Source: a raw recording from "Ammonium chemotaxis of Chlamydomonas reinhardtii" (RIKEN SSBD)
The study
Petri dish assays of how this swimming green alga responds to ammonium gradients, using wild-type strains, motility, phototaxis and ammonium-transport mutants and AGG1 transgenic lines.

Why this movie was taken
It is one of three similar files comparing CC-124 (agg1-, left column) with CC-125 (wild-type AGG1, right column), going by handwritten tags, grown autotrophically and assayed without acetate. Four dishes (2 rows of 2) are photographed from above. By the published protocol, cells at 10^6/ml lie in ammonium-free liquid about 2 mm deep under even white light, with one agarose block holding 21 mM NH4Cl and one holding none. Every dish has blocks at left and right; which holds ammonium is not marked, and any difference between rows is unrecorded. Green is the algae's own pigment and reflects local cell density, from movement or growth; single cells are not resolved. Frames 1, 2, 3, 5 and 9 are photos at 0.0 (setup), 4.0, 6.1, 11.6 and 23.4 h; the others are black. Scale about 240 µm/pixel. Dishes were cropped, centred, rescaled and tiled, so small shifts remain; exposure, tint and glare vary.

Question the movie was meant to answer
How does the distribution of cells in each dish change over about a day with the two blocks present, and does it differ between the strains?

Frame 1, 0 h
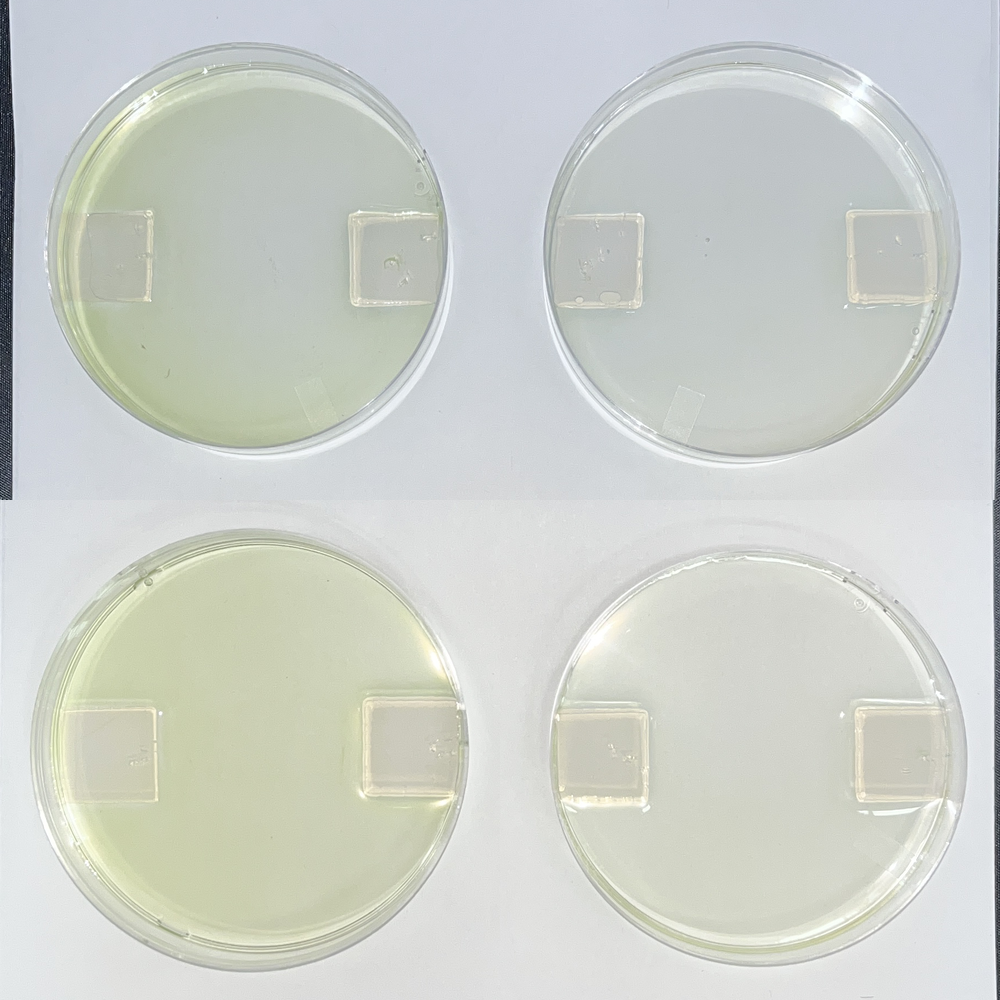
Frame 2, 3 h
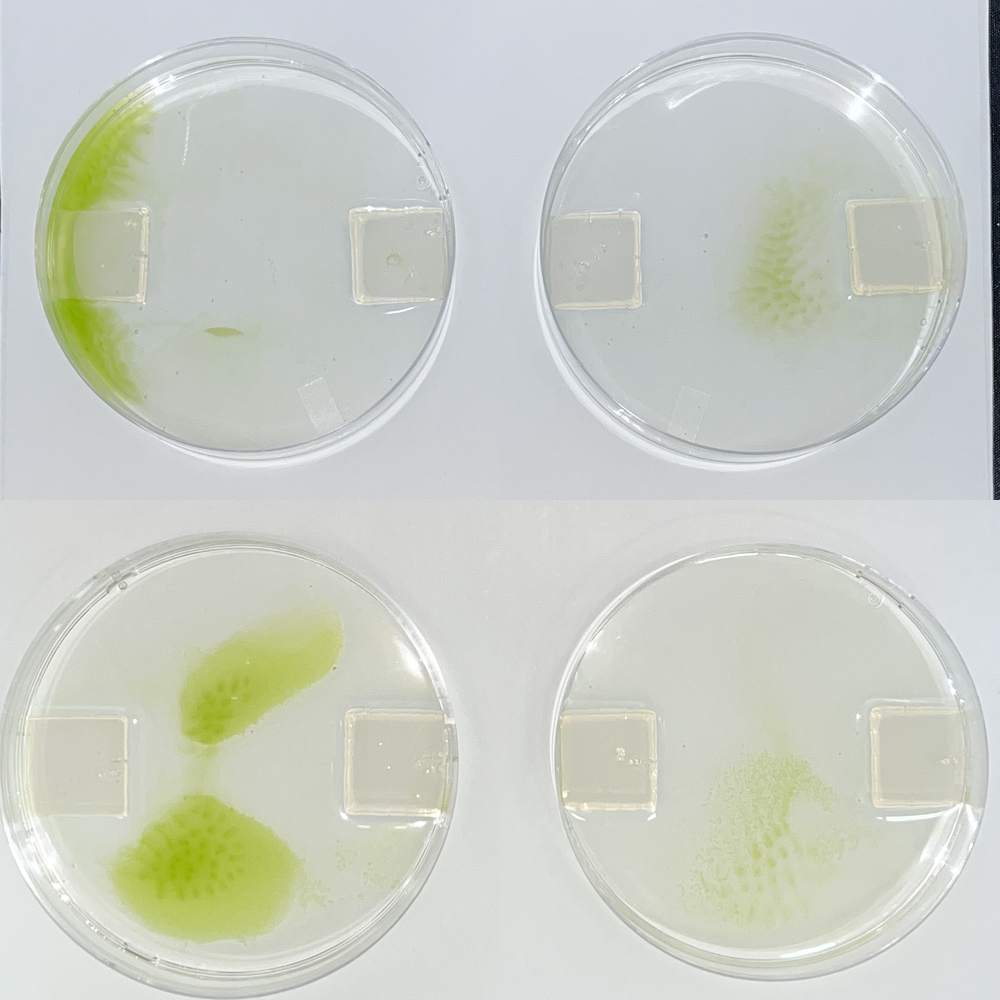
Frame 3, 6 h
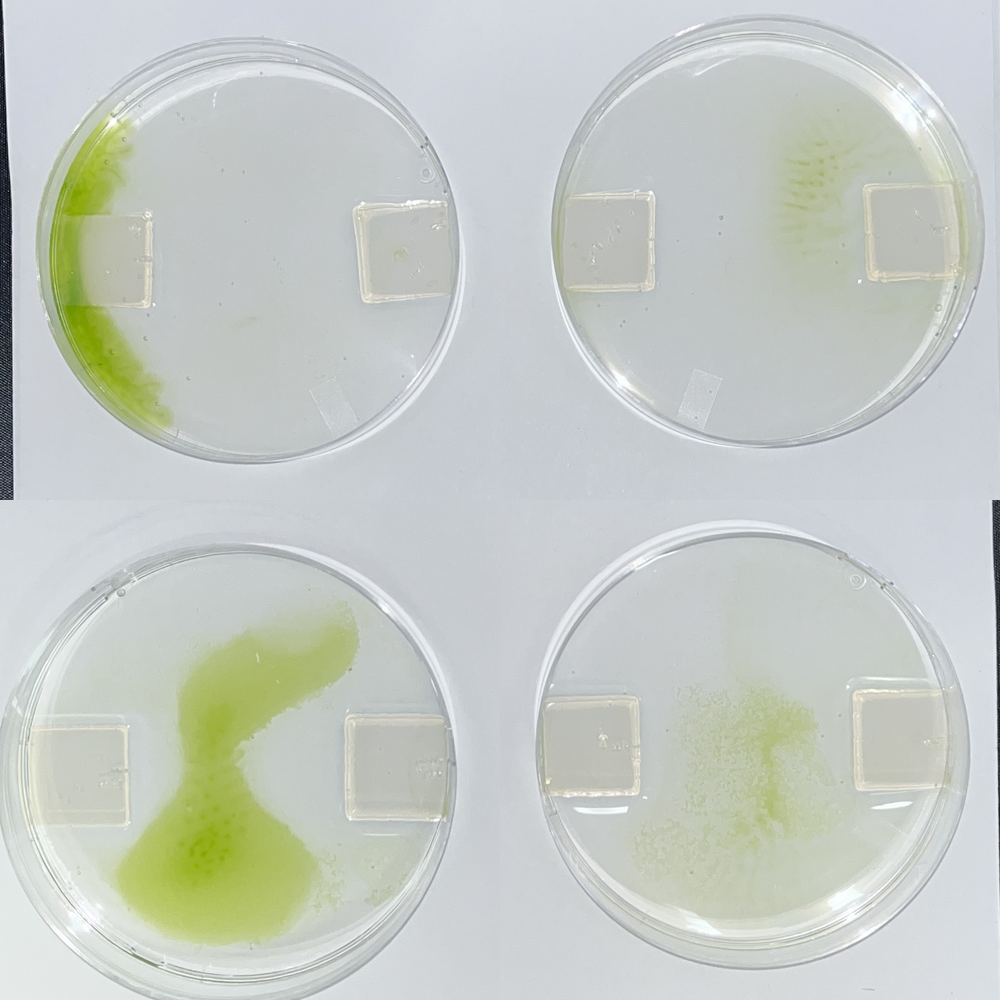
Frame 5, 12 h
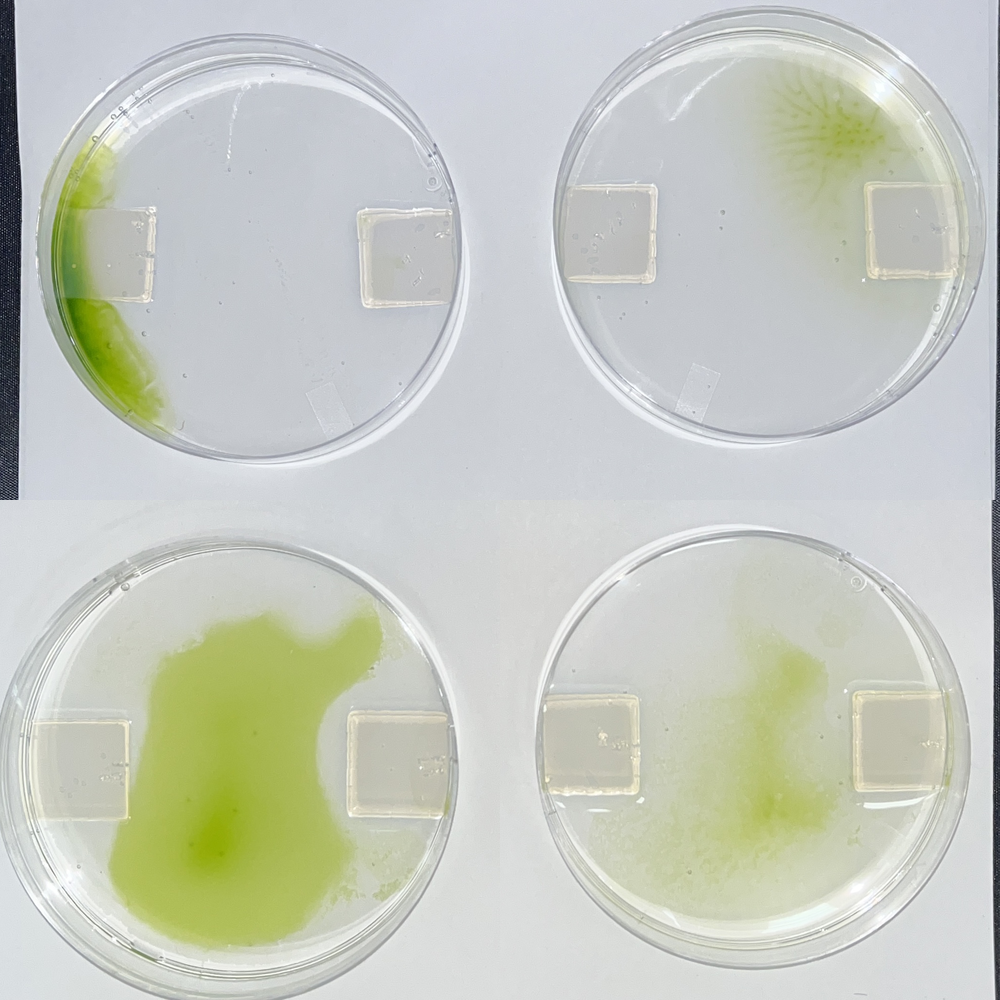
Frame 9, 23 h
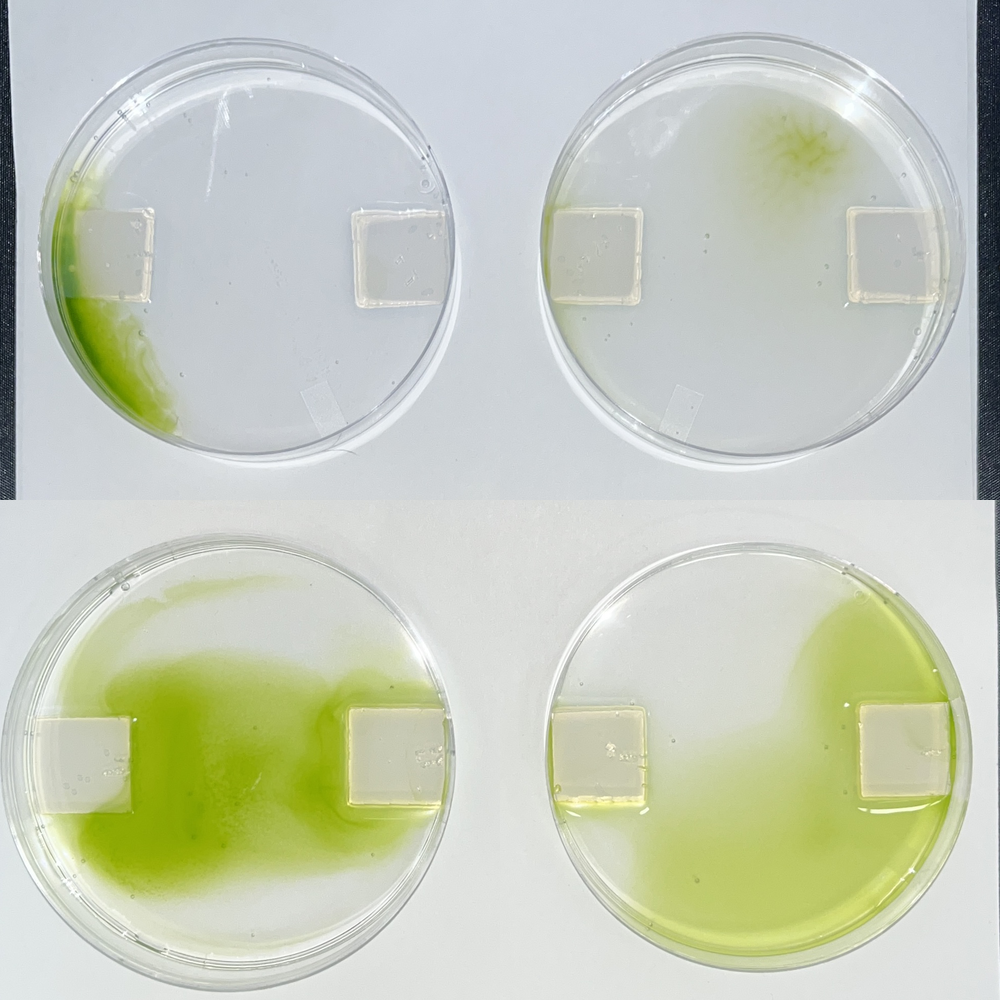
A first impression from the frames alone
Plumes fade in the dishes that gain pigment and persist in the dish that does not. Seen: lower CC-124 and lower CC-125 both show spotted plume arrays or granular patches early. They become smooth sheets by 11.6-23.4 h, while their total pigment rises. Upper CC-125 gains no pigment overall but still has a sharp branching plume array at 23.4 h. Established: bioconvection normally strengthens with cell density, so losing it while getting greener is the opposite of the simple expectation. Inference: cells that resume growth, perhaps on ammonium, may swim upward less, settle or lose flagella, while unfed cells keep swimming. If so, plume presence would be a dish-scale readout of nutritional state that follows the row condition, not the strain. Alternatively, chlorophyll per cell rose without a rise in cell number, or a dense layer hides the plumes.

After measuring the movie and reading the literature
Algal plumes smooth out in dishes that green
In six of six dishes where a swimming green alga gained several-fold more pigment in a day, its plume patterns had largely given way to smoother sheets by 12 hours, while two comparison dishes with little gain kept plumes; but plumes later returned in parts of two greening dishes, and why this happens was not tested.

Swimming Chlamydomonas gathers near the surface, becomes top-heavy and sinks in plumes (established knowledge). The claim was that plumes vanish in dishes that gain pigment, persist where it does not rise, and so report feeding at dish scale. The tests that would decide the cause (cell counts, motility, side views, ammonium against none) cannot be run on these photographs.

What is seen: the lower dishes gained about 6.5-fold in a nonlinear pigment index, the upper ones about 1.3-fold. Both lower dishes went from spots or granules to smooth sheets; upper CC-125 kept a branched array at half its early contrast. Upper CC-124, which the claim left out, barely gained yet became a wall clump without a plume array. Persistence is thus 1 of 2 here.

Across three movies, six of six greening dishes are smoother at 12 h: relative contrast 0.009-0.028 in equal-pigment patches, against 0.063 and 0.101 in the two low-gain dishes that can be measured. Narrower bins keep the order, but in the palest bin this movie's margin is small (4.5 against 3.2), and admitting sheet edges removes it for lower CC-124. Lower CC-124 shows its loss only in denser areas. The comparators are two dishes of one strain, chosen after the fact, and they weaken too. Equal pigment may not mean equal cell number.

The dish-scale rule fails. In 7_11 gain followed the column, not the row. In 6_8, lower CC-125 greened 4.7-fold, was smooth at 12.4 h, and at 24.3 h had a plume lattice on its left half; a smaller one is present in 7_11 lower CC-125. In lower CC-124 here, plumes shrank before pigment measurably rose.

The likeliest account, about 50%, is that many cells in greening dishes pass through a settled or weakly upswimming phase around 12 h. Patches beside one sheet match between 6 and 12 h (0.67-0.82) but poorly from 4 to 6 h and not to 23 h, so settling of the sheet is inferred. Ammonium, division, flagellar loss and the clock are all untested; cells came from a light-dark cycle. Clipping and glare limit dense areas, but the patches compared were unclipped.

The nearest paper opened, Nelson et al. 2023 (PMC10319813), cites Supplementary Fig. S6 for the lack of chemotaxis without acetate. I found no discussion of plumes against greening; its supplement was not viewable. Searches gave no such report, though most hits were not opened.

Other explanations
1. Dish-wide nutritional readout set by row (first reader), about 5%. For: gain splits by row here and in 6_8. Against: by column in 7_11; lattices and smooth areas share a greened dish. Block contents and row meaning are unrecorded; the protocol gives each chemotaxis dish an ammonium block.

2. Reverse or shared cause, about 20%. Cells spread over the dish grow and go smooth, while clumps or swarms stay shaded or nitrogen-poor. For: wall-clumped CC-124 dishes never gain; smoothing starts before measurable gain in lower CC-124. Against: two low-gain CC-125 dishes are not wall-clumped.

3. Division or clock makes cells non-motile, about 10%. For: cells were taken 3-5 h into the dark phase; smoothing at 12 h, lattices at 24 h in two dishes. Against: low-gain CC-125 dishes keep plumes at the same clock time, unless only dividing cells are affected.

4. More pigment per cell, so equal pigment is not equal cell density, about 10%. Not testable here. It weakens every matched comparison.

5. Imaging, about 5%. Clipping explains the unreadable dense area of lower CC-124 at 23.4 h; glare and tint shift the index. It does not explain the 12 h sheets in the unclipped patches used. A view from above sums the whole depth, so plumes beneath a layer would lose contrast but should still add absorbance. Five single photos cannot show motion or the hours between.

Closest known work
PMC10319813 (opened): nearest paper opened. Same assay and strains, very probably the source. It reports clustering and no clear chemotaxis without acetate. What is left as new is only the description that plumes give way to smoother sheets in the dishes that green, with local return.
PMC11621555 (opened by word search only): ammonium chemotaxis and ciliary beat; no convection or plume passage returned.
PMC13014229 (not opened; abstract opening): light-triggered bioconvection rolls in the same species; nothing seen on growth or nutrition.
PMC12806025 (not opened): plume lattices in bacteria; no feeding comparison seen.
PMC10063821 (not opened): light changes alter Euglena bioconvection.
PMC8309284 (not opened): gravitaxis and multiplication of single Euglena after fresh medium; related idea, other organism.
PMC7077844 (not opened): ciliary disassembly and cell-cycle progress in Chlamydomonas; a possible mechanism only.

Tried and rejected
Automatic plume counts: catch sheet edges, flocs and clipped noise (193 false 'plumes' in lower CC-124 at 23.4 h). The red-channel count gave 8-24 detections on the main-movie setup photos. The red-against-green index was too weak in low-gain dishes. Steep-gradient patches were allowed as a check: sheet edges then raise lower CC-124 at 12 h (6.3 and 10.2 x1000 in the two lowest bins), removing the separation there, so flat patches are the basis and the result depends on that choice. Wall-clumped CC-124 dishes had no flat patches at 12 or 24 h; 6_8 upper CC-124 still shows stripes at 12 h (22.6 x1000 in 4 steep patches) but cannot be matched. Texture correlation is confounded by edges and periodic lattices. Circle fits scattered, so fixed centres with margins were used.

